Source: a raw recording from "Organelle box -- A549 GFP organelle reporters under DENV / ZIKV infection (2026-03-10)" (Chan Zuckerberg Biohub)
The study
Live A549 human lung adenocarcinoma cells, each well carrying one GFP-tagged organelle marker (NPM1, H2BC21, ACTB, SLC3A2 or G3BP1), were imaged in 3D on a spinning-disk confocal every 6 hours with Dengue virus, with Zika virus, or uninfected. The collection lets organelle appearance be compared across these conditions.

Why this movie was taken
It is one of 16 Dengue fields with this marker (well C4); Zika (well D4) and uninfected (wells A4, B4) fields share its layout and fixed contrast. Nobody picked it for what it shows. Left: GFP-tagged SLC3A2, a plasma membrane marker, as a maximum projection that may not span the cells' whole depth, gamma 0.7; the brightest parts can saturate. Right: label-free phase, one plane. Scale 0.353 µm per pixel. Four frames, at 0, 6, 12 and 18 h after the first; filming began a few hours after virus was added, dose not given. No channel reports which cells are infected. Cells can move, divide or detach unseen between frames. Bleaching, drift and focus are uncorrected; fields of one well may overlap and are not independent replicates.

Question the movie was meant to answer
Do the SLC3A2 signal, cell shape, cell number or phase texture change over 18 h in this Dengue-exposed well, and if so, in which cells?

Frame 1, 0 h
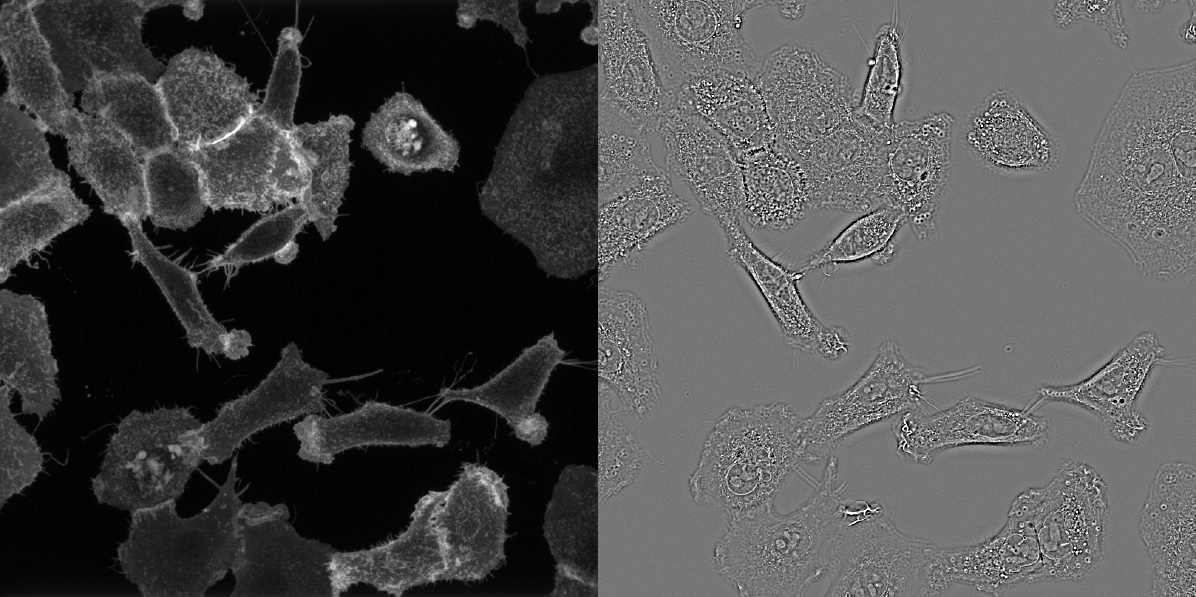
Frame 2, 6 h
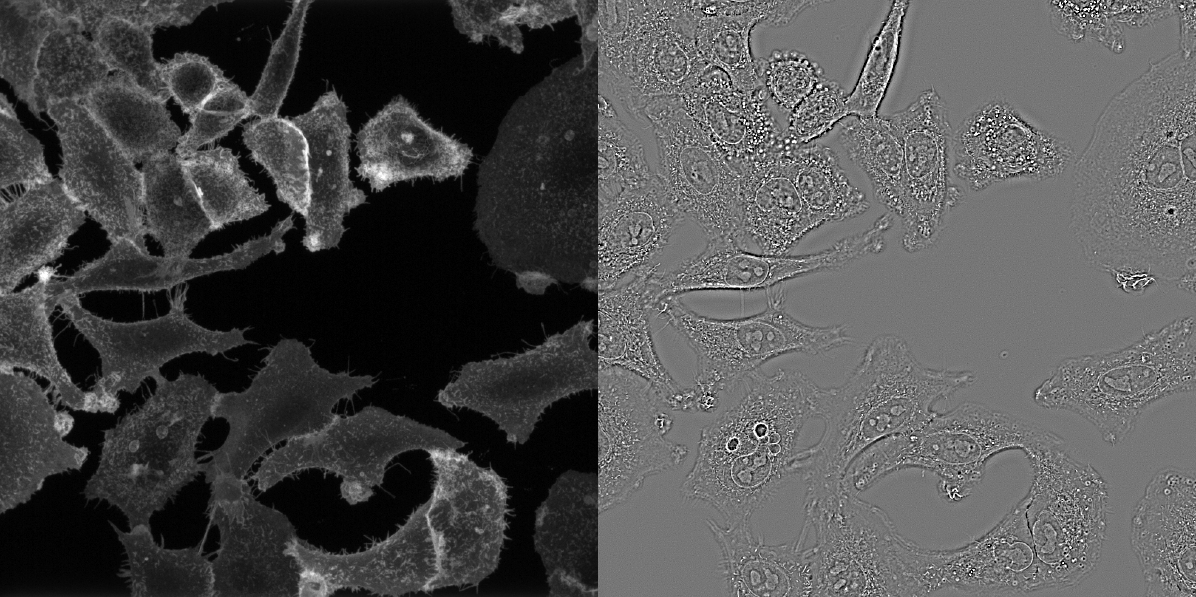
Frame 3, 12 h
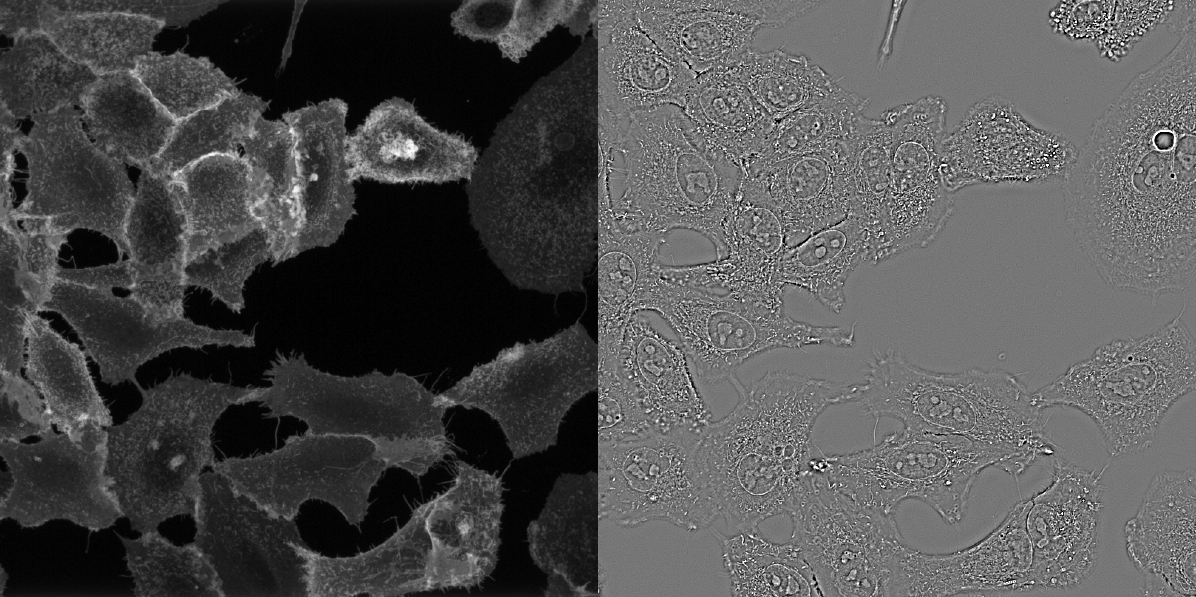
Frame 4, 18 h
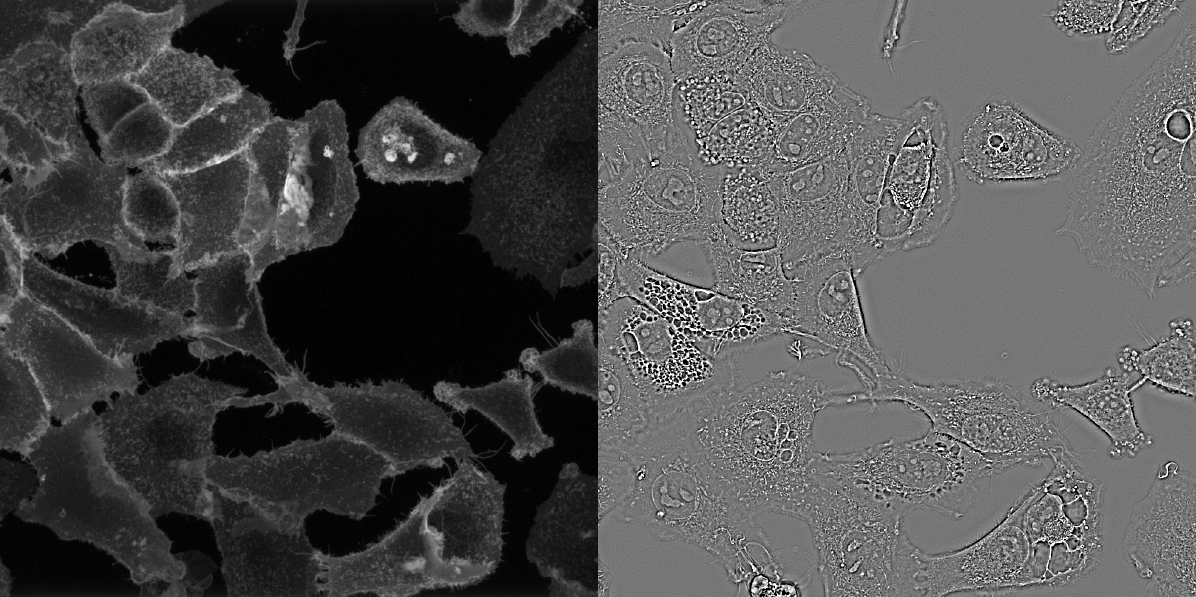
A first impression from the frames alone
Two contacting neighbours fill with small vacuoles within one 6 h interval while the surface SLC3A2 pattern stays intact. At 18 h two adjacent cells are packed with round bodies in phase around intact-looking nuclei; nothing this dense was seen there at 12 h. SLC3A2 still lines their shared border and does not outline the vacuoles. Other cells nearby are unaffected, so the change is abrupt and local. Flavivirus infection can vacuolate ER, so shared infection of sisters or contact spread is possible; stress or inherited cell state could look the same. Cells were not tracked securely from 12 h.

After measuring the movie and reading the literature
Two neighbouring cells abruptly fill with watery vacuoles
In one dengue-exposed field, 2 of 33 lung cells, which looked ordinary at 12 h and now touch along a long border, were packed with small watery bubbles around intact nuclei at 18 h; why this happened, and whether they were infected, is untested.

First, what is missing. No channel shows infection or organelle identity, frames are 6 h apart, and each virus has one well. The available control comparison, 3 of 4 virus fields against 0 of 2 uninfected fields with gross vacuolation or vesiculated death at 18 h, is not significant (p = 0.20) and was scored by eye, unblinded.

What is seen is striking but small: 2 of 33 cells in one dengue-exposed field. At 12 h they have ordinary granular cytoplasm; at 18 h it is packed with round bodies with dark cores mostly 1-2 µm across, while nuclei and nucleoli stay visible. Detected dark, walled compartments go from 3 to 48 in the region. The cells were matched by position and by eye.

The bodies are dark where nucleoli are bright (centre 29, rim 150, background 118), so watery rather than lipid. Phase is a single plane, so vacuoles elsewhere in depth could be missed at 12 h, but both nuclei are sharp in both frames. Display clipping exaggerates the walls; it does not explain why neighbours in the same image look normal. No SLC3A2 rim was detected, but the maximum projection is dominated by surface signal and no positive control was run.

The first reading needs narrowing. A gap separated most of the cells' facing edges at 12 h; the long border is new. SLC3A2 over the left cell fell from 0.131 to 0.082 as it spread. Other cells in the field are vacuolated or dying at 18 h, and a few vacuoles elsewhere are visible at 6-12 h.

The exact pattern recurs in 0 of 5 other movies. Looser relatives occur in DENV_13 and ZIKV_5, not in DENV_4 or two uninfected fields; the Zika vacuoles begin by 12 h. Texture scores do not separate virus from control.

A flavivirus cytopathic effect, perhaps swollen ER, is the best guess at about 55%; stress unrelated to infection is a serious rival. Contact spread is not needed: 3-5 affected cells placed at random give a neighbouring pair in 10-30% of draws.

No paper accompanies the record. The nearest opened paper reviews ER-derived vacuoles and paraptosis-like death in Zika infection. Dengue-associated vacuolation is reported in monocytes, and rising ER signal in dengue-infected cells. What remains new is the sighting in dengue-exposed A549 cells, infection unproven. Dengue NS3 staining with ER and LAMP1 markers, imaging every 10-15 min, and blinded counts over all fields would decide it.

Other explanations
1. Infection-independent stress (medium, light, local damage) or sporadic vacuolation. FOR: 2 of 33 cells, one well per virus, DENV_4 clean, field comparison p = 0.20. AGAINST: 0 of 2 uninfected fields over the same 18 h. About 35% as cause.
2. Macropinosome or endolysosome swelling (methuosis-like), with or without infection. FOR: watery, a few larger vacuoles, A549 can do this (PMC9267113, abstract only). AGAINST: no SLC3A2 rim detected, a weak test. About 25% as compartment; unidentified or mixed compartment about 35%.
3. Contact spread or a local death signal. FOR: a long border formed in the same interval. AGAINST: most other contacting neighbours are unaffected; infection acquired after 12 h would have under 6 h to act; earlier contact at 6 h at a corner means timing of contact is not clean. About 5%.
4. Sister cells sharing state or infection. Separate cells at 12 h, and probably at 6 h; earlier lineage not resolved. About 15%, not testable here.
5. Lipid droplets: cores are dark where nucleoli are bright. About 2%.
6. Imaging artefact: phase is one plane, so vacuoles outside that plane at 12 h could be missed, but nuclei of both cells are sharp at 12 and 18 h and the bodies surround them in that plane. Reconstruction and display clipping (1st and 99th percentiles 0 and 255 at 18 h) exaggerate walls and contrast. Normal neighbours in the same frame argue against focus, drift or splicing. About 2%.

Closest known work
NEAREST OPENED: PMC6971992 (opened, passages), a review of Zika ER-derived vacuoles and paraptosis-like death seen by time-lapse and EM. Same: cytoplasm-filling vacuoles in a flavivirus setting. Differs: Zika; organelle identified there, not here. What is left as new: only the sighting of 2 such cells in a dengue-exposed A549 field, infection unproven.
PMC5470047, Monel et al. 2017, the original (NOT openable; known through citing papers).
PMC7508361 (opened, passages): Zika vacuolates human myoblasts at 48 h. Other virus and cell.
PMC9555206 (opened, passages): Zika vacuoles in neural progenitors. Other virus and cell.
PMC9640912 (opened, passages): perinuclear ER signal rises in dengue-infected cells over 20 h. Same virus; signal, not vacuoles, in the passages read.
PMC8121593 (opened, passages): dengue exposure vacuolates blood monocytes (82.5% vs 24.1% at 24 h). Same virus, so dengue-associated vacuolation is itself known; other cell.
PMC4488468 (opened, passages): dengue passes by contact between mosquito cells. Relevant only to the spread rival.
PMC6249643 (opened, passages): label-free imaging of vaccinia, herpes and rhinovirus effects; no vacuole passage found.
PMC9267113 (not opened, abstract): drug-induced methuosis in A549.

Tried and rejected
Measurements against the reading: uninfected granular cells reach 0.34 on the dark-density map, against 0.386 for the pair and 0.387 in the Zika field; the area above threshold in uninfected2_14 (13,554-26,125 px) overlaps the virus fields. The closed-compartment count is highest in the main 18 h frame (104, next 67), but its cluster score ties with an uninfected cell at 0 h (10 each), and the Zika 18 h frame scores no higher than controls (41 against 42 and 57) because the detector misses larger vacuoles. Control comparison therefore rests on unblinded viewing. A dense patch at the edge of uninfected2_14 at 18 h looked granular on zoom, and an uninfected1_5 cell at 18 h has a single dark inclusion. Vacuoles in ZIKV_5 are present at 12 h. Rim test lacks a positive control. Pairing test not significant for 3-5 affected cells. NOT RUN: counts of affected cells with denominators in the other five fields, blinded scoring, the remaining wells' fields (five-movie limit used). CANNOT BE RUN: infection status, organelle identity, lineage, timing within 6 h.

